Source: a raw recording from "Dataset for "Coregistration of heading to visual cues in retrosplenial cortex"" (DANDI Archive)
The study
The authors ask how mouse retrosplenial cortex aligns the sense of heading with visual landmarks. Awake head-fixed mice sit in a round, air-floated chamber with visual cues on its wall while calcium activity is imaged.

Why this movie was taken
It is one of many recordings made under different rotation conditions, not chosen for what it shows. A motor turns the chamber (wall and floor) around a female mouse, SKKS091 (TITL-GCaMP6s, Slc17a7-Cre); the star-and-bar wall pattern repeats every 180 degrees. First rotation block, lit according to the protocol. One two-photon panel shows excitatory neurons expressing GCaMP6s, brighter when calcium rises from firing. The clip covers 0 to 59.6 s in 150 frames, about 0.4 s apart, each averaging 4 raw frames (timed at 10 frames/s as in the paper; the file states about 20). Heading starts at 311 degrees and changes by about 30 degrees every 1.5 s; full turns end at 17.9, 35.6 and 53.4 s. Cue positions were not recorded. Pixels 1.36 µm; central crop, lightly smoothed, fixed contrast. Sideways motion was corrected by rigid shifts; focus shifts remain, and bleaching is uncorrected. The picture may be rotated or mirrored.

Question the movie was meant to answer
Does the activity of individual retrosplenial neurons relate to heading relative to the visual cues as the chamber turns, and if so, how?

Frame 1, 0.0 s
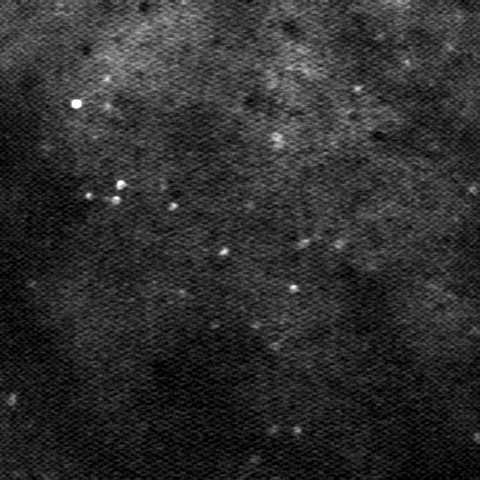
Retrosplenial cortex sits between visual areas and the brain's head-direction circuit, and other work shows that some of its neurons fire at particular headings while others follow visual landmarks. Here its excitatory neurons carry GCaMP6s: spikes open voltage-gated calcium channels, calcium binds the sensor's calmodulin, and fluorescence climbs over a few hundred milliseconds, then decays over about a second or more. Each bright cell therefore reports recent firing, slightly late.

The mouse's head is fixed, so turning the chamber moves the landmarks around her without the vestibular signal of a real head turn. Because the wall pattern repeats every 180 degrees, a purely visual neuron should respond at two opposite headings per turn, whereas a neuron that responds at only one must draw on something more, such as an internal heading signal or memory of the previous view.

At heading 311 degrees, most neurons are dim, while about a dozen compact somata stand out, including a tight trio and one very bright cell above it. The hazy background is probably neuropil, unresolved dendrites and axons, and the round dark spots may be vessels or unlabelled cells. One frame cannot separate firing from high resting fluorescence; the steadily bright cell could be overfilled with sensor or unhealthy.

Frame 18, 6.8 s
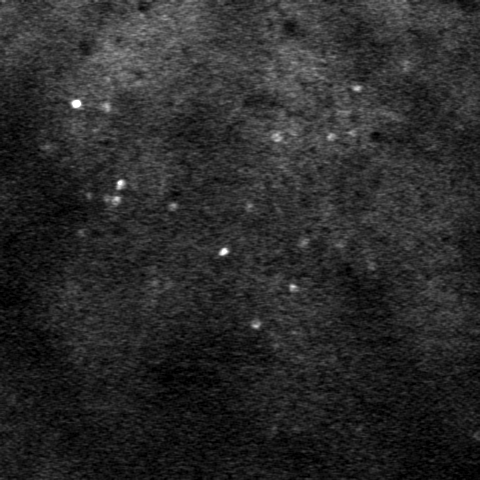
Different neurons fire briefly at different moments as the chamber turns through about 135 degrees, which is what heading or landmark tuning would look like, though a single pass could equally catch spontaneous firing or responses to movement or arousal. One neuron in the right half is bright near 1.2 s and fades over the next two seconds. A ring-shaped soma brightens at 0.8 s, dips at 2.0 s, flares again at 3.2 s and drops by 4.4 s; its neighbour brightens at 4.4 to 5.6 s, and a lower cell peaks near 5.6 s. Another neuron, bright at the start, goes quiet and returns by 6.4 s. The ring's dark centre fits healthy GCaMP6s, which largely stays out of the nucleus.

Because other somata hold steady, a shift in focus across the whole field is unlikely, though local shifts remain possible. The brightest cell never changes, strengthening the suspicion of overfilling.

The test is recurrence: the ring cell should flare again near 12 s if it follows the repeating pattern, or only near 21 s if it follows unique heading. Its two flares only 2.4 s apart already hint that it is not sharply tuned.

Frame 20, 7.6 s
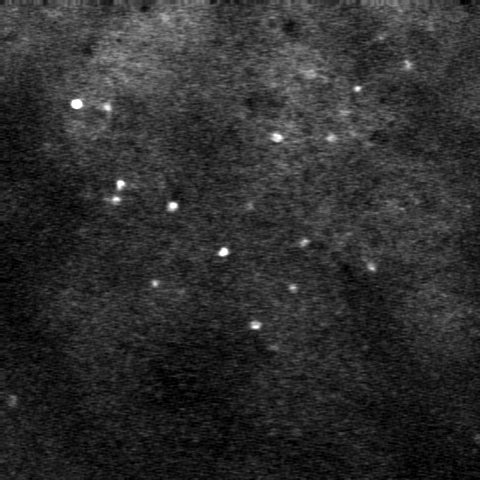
Many scattered neurons brighten together while the cues move only about 16 degrees, and this synchrony points to an input they share, such as movement or arousal, rather than to heading tuning alone. The neuron beside the trio rises most, step by step over 0.8 s, a pace GCaMP6s follows when spiking builds, and several distant somata brighten with it. The ring-shaped upper soma fills in as its signal climbs again. A few faint cells around the trio fade meanwhile, so not every neuron joins.

An edge band shows that the motion correction shifted this frame, so the mouse may well have moved. The fine texture of the background keeps its pattern, which gives no sign of a large depth shift, though a small one remains possible. The saturated cell looks broader too; this could be slight refocusing or its own calcium.

The neuron beside the trio remains the best candidate for individual firing; tuning would predict its return near 16.5 s (repeating pattern) or only near 25.4 s (unique heading).

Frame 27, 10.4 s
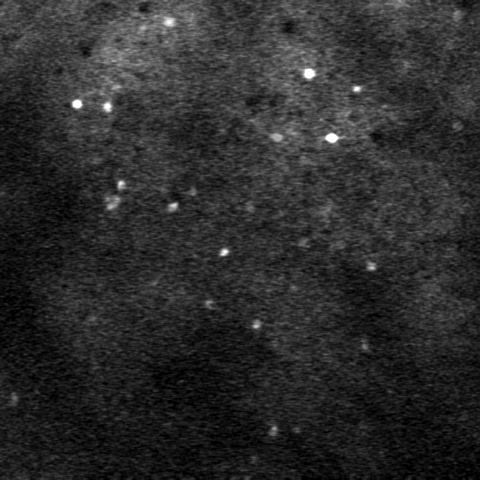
Firing now shifts between individual neurons as the chamber turns another 56 degrees or so. An upper neuron, nearly invisible at 7.6 s, switches on by 8.0 s and stays bright to 10.4 s, a plateau longer than one brief burst would probably leave, so it likely keeps spiking. Below it, one neuron also rises at 8.0 s, stays moderate, then climbs to its maximum at 10.4 s, while its neighbour, the ring-shaped soma, fades steadily.

These opposite changes, with other somata nearly stable, favour separate firing over a common focus or arousal change. In the trio, the compact lower cell dims from 8.0 s while a fainter body just beside it brightens, so the outline turns irregular; two adjacent neurons exchanging activity explain this without a tissue shift, as the surrounding texture stays the same. The neuron beside the trio declines over about two seconds, compatible with calcium clearing after real activity.

Tuning remains untested. Both upper neurons began at 8.0 s, so each should switch on again near 16.9 s if it follows the repeating pattern, or only near 25.9 s if it follows unique heading.

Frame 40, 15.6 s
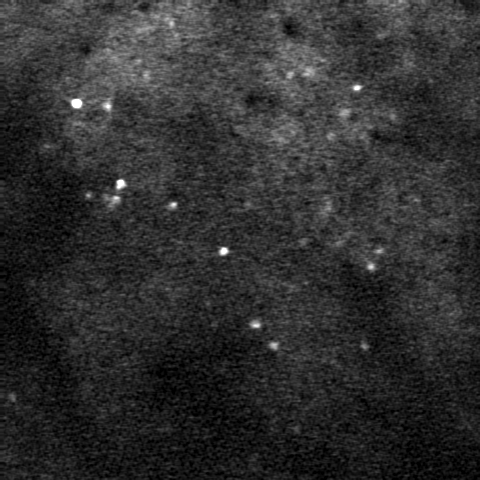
Two upper neurons finish a long bout of firing while others take over, across roughly 105 degrees of rotation. Both are still bright at 12.8 s, drop by 14.0 s and are nearly lost in the neuropil by 15.6 s, a fall compatible with GCaMP6s clearing once spiking stops. The upper one spans about 100 degrees from its onset, broad for a sharp heading response. Its dip at 12.0 s and recovery could mean a second burst, but the soma beside the trio dips too, so a shared pause or brief tissue motion may contribute.

A neuron in the right half peaks near 14.0 s; the trio's upper cell, faint then, climbs to its brightest by 15.6 s. A low central pair also brightens from 14.8 s. The texture of the tissue stays constant through these exchanges, so they are mostly firing rather than refocusing.

The ring-shaped soma sinks to background by 12.0 s and stays there, just when the repeating-pattern prediction called for a flare; that counts clearly against it. Both upper neurons have now returned close to baseline, making their 16.9 s tests readable.

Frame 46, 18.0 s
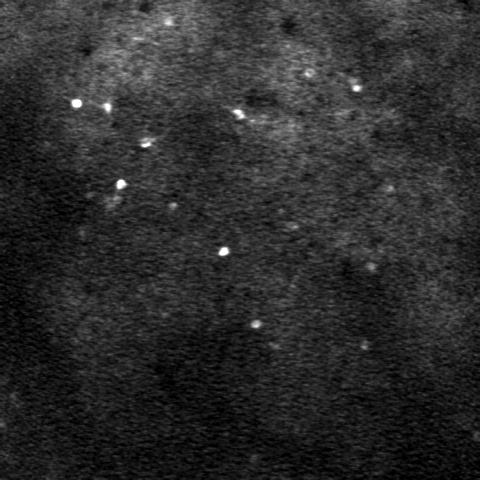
A new group of neurons becomes active as the chamber completes its first turn, while several others quieten. The upper neuron that fired from 8.0 s lights up again as a ring at 16.0 s and fades over two seconds, as calcium clearance would allow. At 16.4 s a soma above the trio switches on, another flashes beside an already bright upper cell, and an elongated neuron beside the dark vessel-like spot begins to rise, reaching near-full brightness by 17.2 s and holding it. A thin process beside this soma also brightens, probably a dendrite carrying the same calcium signal.

Several cells, fine fibres and the neuropil haze brighten together at the first step while the tissue texture holds, so a shared input, such as arousal, fits better than a depth shift.

The upper neuron's return comes about 0.9 s before its repeating-pattern time of 16.9 s, in mild support, though it falls within this shared rise. The other upper neuron, below it, stays dark, and the soma beside the trio dims rather than surging near 16.5 s; both count against a repeating-pattern response. Back at the starting heading, the trio's lower members are faint, unlike at 0 s, so heading alone does not fix their brightness.

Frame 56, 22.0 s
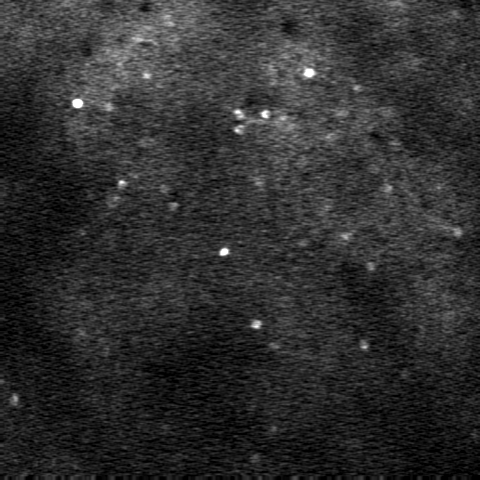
Firing moves to a different set of neurons as the chamber turns about 80 degrees into its second turn. The soma above the trio fades by 20.0 s, and the trio's upper cell dims more gradually, as expected when spiking slows and calcium clears. Meanwhile the upper neuron, a faint ring at 18.0 s, brightens for a third time from 19.6 s, opposite to these neighbours, which favours real spiking. Its onsets at 8.0, 16.0 and 19.6 s share no fixed spacing in heading, so it is not sharply tuned.

The elongated neuron falls after 19.2 s, while another soma beside the vessel-like spot appears at 20.0 s and dims by 20.8 s. By 22.0 s both brighten abruptly with a third cell close by. Scattered distant somata, one with a thin process, and the neuropil haze rise from 21.6 s, and an edge band marks a motion correction. The tissue texture is unchanged, so a movement with shared arousal explains this burst better than a depth shift.

The ring cell's place stays dark around 21 s, so its unique-heading prediction fails as its repeating-pattern prediction did.

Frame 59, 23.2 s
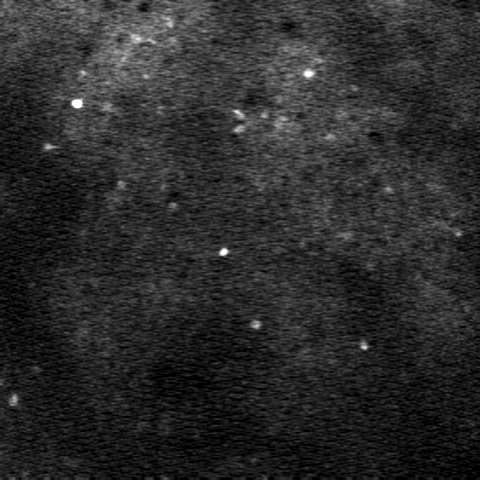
The burst seen at 22.0 s breaks up within 1.2 s, while the cues move only about 24 degrees, and individual neurons now go separate ways. Of the three active cells beside the vessel-like spot, one round soma loses about a third of its signal by 22.4 s and is almost lost in the neuropil by 23.2 s. Its two neighbours, including the elongated neuron, dim far less. Such different fates so close together suggest that the round cell stopped spiking and cleared its calcium; the pace fits the half-decay of roughly 0.5 s measured in other GCaMP6s mice [PMC4177405].

Several distant somata and the neuropil haze fade over the same interval, as a passing wave of arousal would leave them, while fine upper fibres become clearer. Against this trend, a soma with a short process, barely visible at 22.4 s, brightens at 22.8 s and holds: probably new firing.

If tuned, the round cell should return near 30.9 s (repeating pattern) or only near 39.7 s (unique heading).

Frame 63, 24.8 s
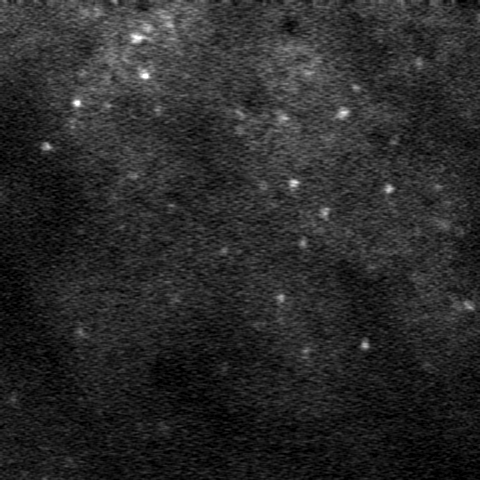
The imaged tissue probably moves to a different depth between 24.4 and 24.8 s, so most of this sudden turnover need not be firing. A compact central soma stays bright through 24.4 s, then almost disappears within 0.4 s, faster than GCaMP6s normally releases calcium. In the same step the presumed overfilled cell shrinks, dark vessel-like spots change, and several somata sharpen or appear across the right half. An edge band shows that motion correction also shifted this frame. The mouse may have moved, and arousal could add real firing.

Before that step, changes are slower and easier to read as calcium. A bright upper soma dims gradually from 23.2 s, as if its spiking had slowed, while another, near the bright fibres, builds from 23.6 s, suggesting renewed firing while the cues turn only about 32 degrees.

This shift compromises the unique-heading tests due near 25.4 and 25.9 s: a missing cell could be silent or simply out of focus.

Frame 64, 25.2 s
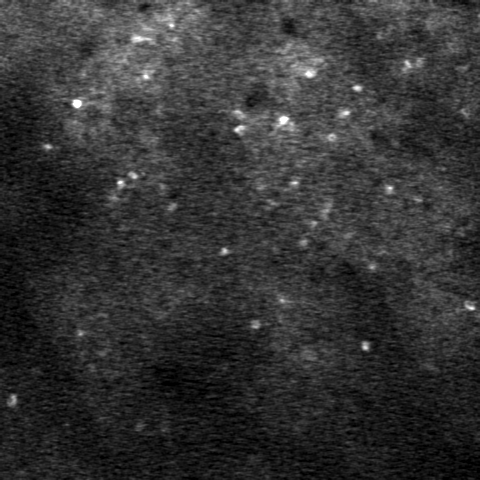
A wave of activity sweeps the field just after the tissue jolt, while the cues turn only about 8 degrees. The neuropil haze rises by about a quarter within 0.4 s, everywhere in the field, and exceeds its level before the jolt, which a simple return of focus would only restore. The rise probably reports calcium entering many dendrites and axons at once, as movement and arousal would produce.

The tissue also moves back towards its earlier depth: its texture recovers, the presumed overfilled cell regains its breadth and the trio re-emerges. A central soma returns in the same place as the one lost at 24.8 s, so that cell had left focus rather than stopped firing, although it comes back dimmer. Many other somata reappear, and for each of them refocusing and spiking are hard to separate.

The three cells beside the vessel-like spot brighten together, one of them strongly. With the trio visible again, the 25.4 s test is more readable than I feared: the soma beside it is still faint at 25.2 s, weak evidence so far against unique-heading tuning.

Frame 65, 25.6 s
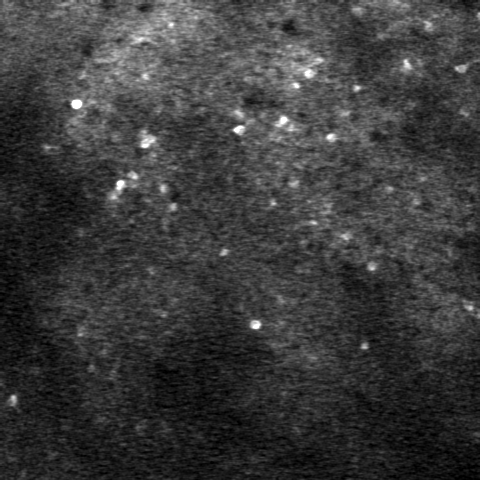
The shared wave of activity climbs further while the cues turn only about 8 degrees. The neuropil haze reaches roughly 40% above its level before the jolt, and many somata across the field brighten with it, so movement-related arousal or another common drive probably dominates over heading here. The presumed overfilled cell broadens again and the trio strengthens, which could be last refocusing or shared calcium, whereas several somata in the right half and near the upper fibres dim.

The strongest newcomer is an irregular soma or tight cluster above the trio, nearly invisible at 25.2 s. A lower central soma also brightens clearly. GCaMP6s can rise this fast in a strong burst. The first lies where the soma above the trio switched on at 16.4 s, so it has returned after about half a turn, as repeating-pattern tuning predicts, but its timing coincides with the common wave; another return near 34.5 s would test this.

The soma beside the trio now brightens modestly, so my evidence against its unique-heading response at 25.4 s weakens, though its neighbours brighten too.

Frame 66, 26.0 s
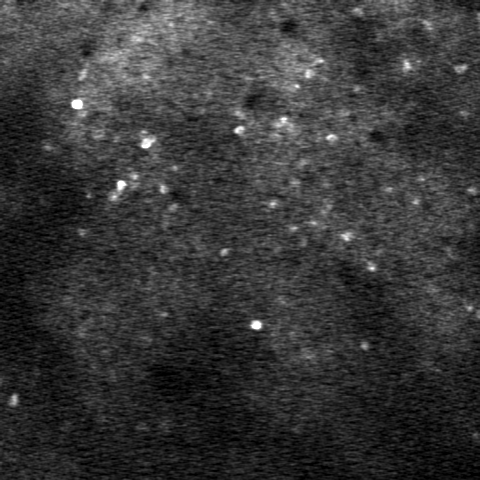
The shared wave begins to ebb, and individual neurons separate again. The neuropil haze slips back, several upper somata dim, and the cell or cluster above the trio stays bright but more compact. Two somata, one beside the dark vessel-like spot and one farther along, turn from filled discs into a ring and a crescent within 0.4 s while losing about a tenth of their signal. GCaMP6s is largely kept out of the nucleus, so a slight fall in calcium can uncover the dark centre, and so can a small change of focal plane; the stable tissue texture argues against a large one.

The lower central soma brightens further as its dim part fills in, so its burst probably continues.

The soma beside the trio stays modest without surging, weakly against its unique-heading prediction. The tests due near 25.9 s now split the two upper neurons of 8.0 s. The upper one is fading without a new onset, against unique-heading tuning. The lower one is the crescent: it has brightened since 25.2 s, on time for a unique-heading return, but inside a wave that lifted many cells.

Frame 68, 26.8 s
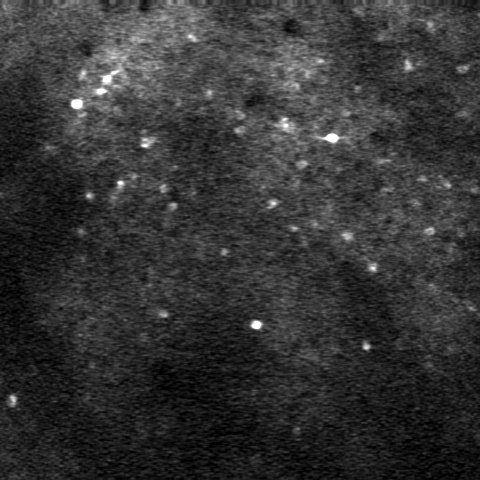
The crescent neuron is probably firing a strong burst while the cues turn only about 16 degrees. Its body fills by 26.4 s and saturates by 26.8 s, with thin extensions on both sides that are probably dendrites carrying the same signal, though motion blur could stretch it. This stepwise rise, while the presumed overfilled cell barely changes, the neuropil haze stays below its 25.6 s level and the ring-shaped soma near the vessel-like spot fades, is hard to explain by refocusing or shared arousal alone.

This is the lower of the two upper neurons that fired from 8.0 s. It now fires over some of the same headings one full turn later, and it stayed dark after half a turn, as unique-heading tuning predicts; its link to the common wave keeps this tentative.

Beside the presumed overfilled cell, two bodies and a thin process go from faint beads at 26.4 s to very bright at 26.8 s. They could be two neurons firing together or one with its dendrite. The trio and the cluster above it dim, compatible with calcium clearing.

If the crescent neuron is tuned, it should return near 35.7 s (repeating pattern) or only near 44.6 s (unique heading).

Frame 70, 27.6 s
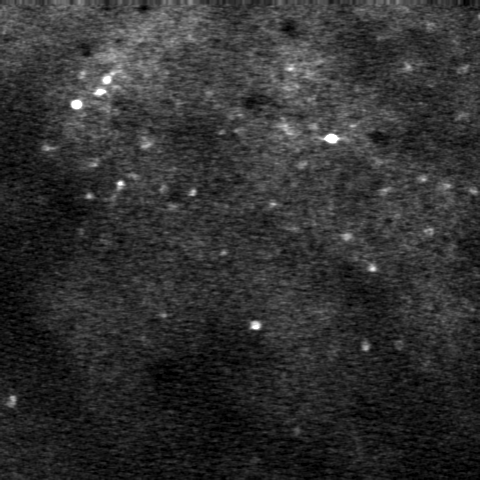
The strongly active neurons keep their calcium high while several weaker ones quieten, as the cues turn about 16 degrees. The crescent neuron stays saturated with short extensions on both sides for 0.8 s, so momentary motion blur no longer explains its brightness well. It may still be spiking, though GCaMP6s clears slowly and saturation would hide an early decline. The two bodies beside the presumed overfilled cell also stay bright and become rounder while the thin process fades, which favours lasting activity in them over a one-frame artefact.

The cluster above the trio dims in two steps, and the neurons near the vessel-like spot fade too. The neuropil haze has meanwhile lost most of the rise it gained by 25.6 s, decaying at a pace GCaMP6s allows, so the common wave is clearing rather than the tissue moving.

Against this fading, a soma to the side of the trio appears at 27.2 s and holds: probably new firing. The same place glowed faintly from about 8.4 s, roughly one turn earlier. If tuned, it should return near 36.1 s (repeating pattern) or only near 45.0 s (unique heading).

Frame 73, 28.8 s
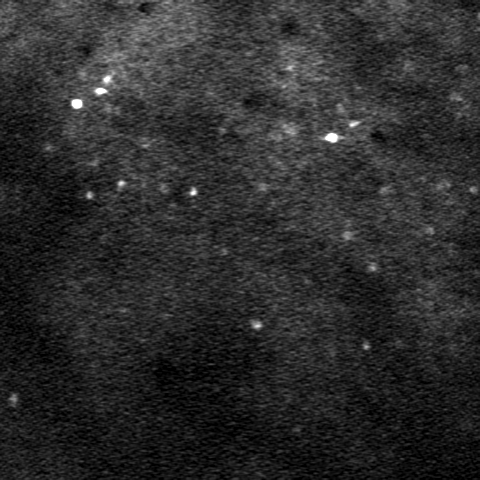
Two neurons strengthen while many others quieten, as the cues turn about 24 degrees. Close to the crescent neuron, near a second vessel-like spot, an elongated soma emerges at 28.0 s and brightens stepwise to 28.8 s, while the crescent neuron stays saturated and the presumed overfilled cell barely changes; spiking fits better than refocusing. This is not the elongated neuron that rose at 16.4 s, which lies beside the other vessel-like spot, well away, and is now dark. The new cell was silent through the first turn and a half, so this is its first bout. If tuned, it should return about half a turn later, near 37 s (repeating pattern), or only a full turn later, near 46 s (unique heading). The soma to the side of the trio also brightens at 28.0 s and holds, supporting firing.

Of the two bodies beside the presumed overfilled cell, the farther one shrinks and dims while its neighbour stays saturated, making two separate neurons somewhat likelier. The lower central soma and several scattered ones fade gradually, as calcium clearance or waning arousal would produce.

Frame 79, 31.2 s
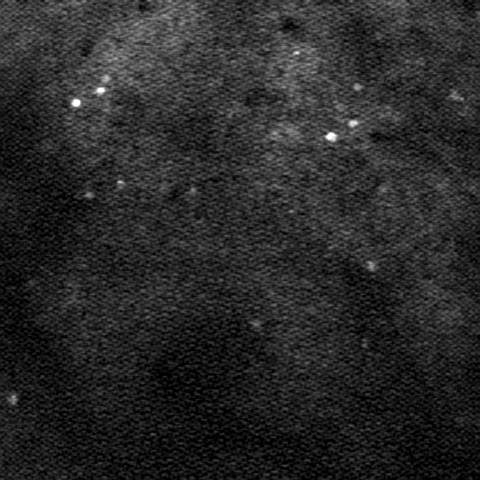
Most active neurons are winding down, while the crescent neuron and its elongated neighbour hold on, over about 48 degrees of rotation. The soma to the side of the trio fades over two seconds, with a small flicker, and is almost lost by 31.2 s. That pace fits GCaMP6s clearing after spiking stops. The lower central soma and several scattered cells fade too, as waning arousal would leave them; the presumed overfilled cell is also smaller by 31.2 s, so slow drift or a change in its own calcium may contribute.

The crescent neuron stays saturated for most of the interval, losing its extensions and becoming compact by 31.2 s. Its bout now spans over 80 degrees, broad for a sharp heading response, though slow clearance lengthens it. The elongated soma beside it peaks at 30.0 s and then starts to dim.

Against the decline, a soma above the elongated one reappears at 30.0 s and holds. It is the upper cell that was bright for most of the first 23 s, so it fires too often and too long for sharp tuning. The round cell's place stays dark near 30.9 s, evidence against its repeating-pattern prediction.

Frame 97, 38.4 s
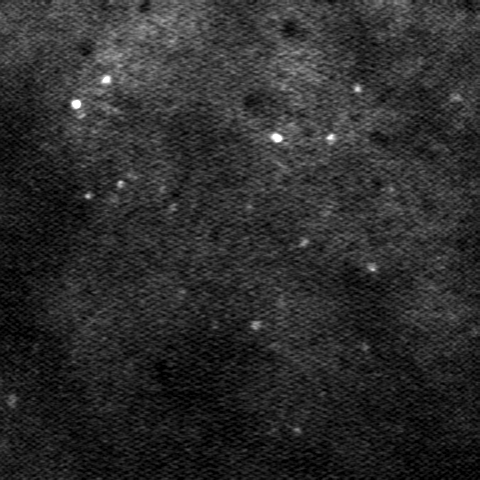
Neurons hand firing on through about 145 degrees of rotation. A soma in the trio's area saturates by 32.4 s and declines over the next six seconds, while another to its side brightens at 34.8 s and then dims: separate bouts, probably ending in slow calcium clearance. Beside the presumed overfilled cell, the nearer body fades by 33.6 s and the farther one builds to 36.0 s, supporting two separate neurons.

The presumed overfilled cell itself weakens by 36.0 s and saturates again at 37.2 s, when several neurons brighten. The tissue texture shows no matching depth shift, so shared arousal is likelier and the cell may carry real calcium signals, making it a less safe focus marker than I assumed.

The crescent neuron fades by 36.0 s and returns by 37.2 s, about a second after its 35.7 s repeating-pattern time, in mild support. Its neighbour, ring-shaped at 37.2 s, saturates by 38.4 s while it dims, favouring a real burst. This is the ring cell of 3.2 s, dark since about 12 s: it has missed several half-turn and full-turn returns. If it is tuned now, it should come back near 47.3 s (repeating pattern) or only near 56.2 s (unique heading).

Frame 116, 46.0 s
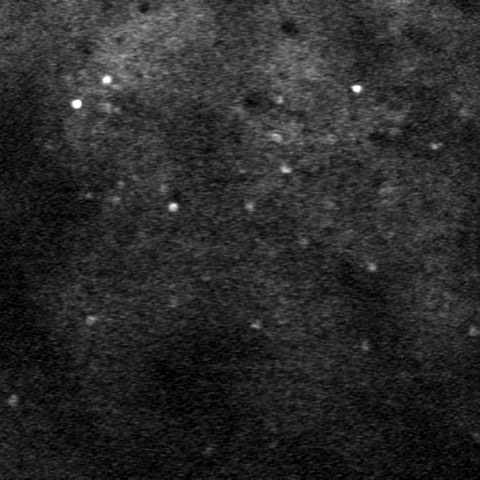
Neighbouring neurons beside the vessel-like spots take turns firing across about 150 degrees of rotation. The crescent neuron peaks again at 39.2 s and fades over the next few seconds, as calcium clears; the elongated soma next to it flares at the same moment, about half a turn after its 30.0 s peak. The ring cell dims gradually to 40.8 s and is saturated again from 42.0 to 44.4 s. That fall keeps a pace GCaMP6s allows and the tissue texture holds steady, so this is probably a pause and a second burst rather than refocusing; bouts only 4 s apart do not fit sharp tuning. A soma just below saturates at 40.8 s, then fades gradually, its own separate burst.

The soma beside the trio switches on at 41.6 s and stays bright. The ring cell dims again by 46.0 s while one upper soma saturates, opposite changes that favour firing.

The crescent neuron stays faint at 44.8 s while its neighbours are in focus, evidence against sharp unique-heading tuning. The soma to the side of the trio that was due near 45.0 s stays dark after only a faint glow at 39 to 40 s, so it fails both its predictions.

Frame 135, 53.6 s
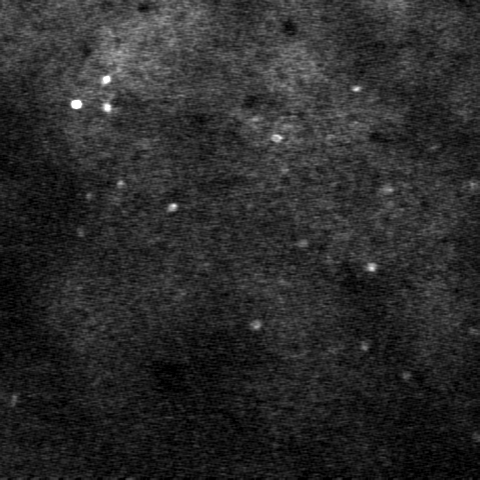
Three neurons near the vessel-like spots fire almost together and then quieten at different rates, across about 150 degrees of rotation. The ring cell, the crescent neuron and the elongated soma brighten sharply by 47.2 s, two to saturation, while the presumed overfilled cell holds and the upper soma from 46.0 s and the soma beside the trio dim; this favours real spiking, probably from shared input. The elongated soma is much weaker by 48.4 s and the crescent neuron is nearly lost by 51.2 s. The ring cell, the largest, declines into a dark-centred ring, as expected once calcium falls enough to reveal the sensor-poor nucleus.

The elongated soma has now peaked at 30.0, 39.2 and 47.6 s, close to the 8.9 s of half a turn, as the repeating pattern predicts. The crescent neuron was active with it each time. The ring cell also meets its 47.3 s prediction, but its extra burst at 42 to 45 s argues against sharp tuning.

Beside the presumed overfilled cell, the body active since about 35 s dims by 51.2 s as a third one nearby, distinct from the earlier pair, brightens, and both are bright by 53.6 s: separate neurons.

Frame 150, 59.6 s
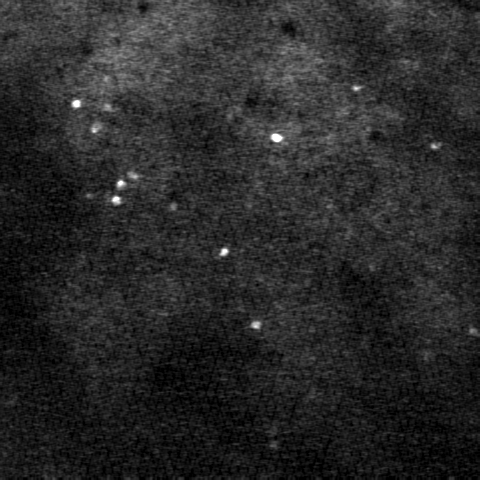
Firing passes to a new group of neurons as the chamber turns about 120 degrees into its fourth turn. The ring cell fills to saturation by 55.6 s and stays there, while the presumed overfilled cell barely changes at first, so renewed spiking fits better than refocusing. Its rises by 38.4, 46.8 and 54.8 s are roughly half a turn apart, but the extra burst from 42.0 s, this long bout and its silence from 12 to 36 s argue against sharp tuning. The crescent neuron fires briefly again at 54.8 s, about half a turn after its 46.8 s onset, so it now repeats near two opposite headings. The elongated soma stays dark near 56.5 s, when its half-turn rhythm called for a fourth peak.

Two cells of the trio build from faint to bright by 56.8 s, and a central soma appears then and holds, where one was bright until 24.4 s. Meanwhile both bodies beside the overfilled cell fade over several seconds, compatible with calcium clearing. The overfilled cell shrinks by 59.6 s, so slight drift may contribute.

The trio was faint on return to the starting heading, again unlike 0 s. With just over three turns and unrecorded cue positions, tuning remains suggestive, not established.

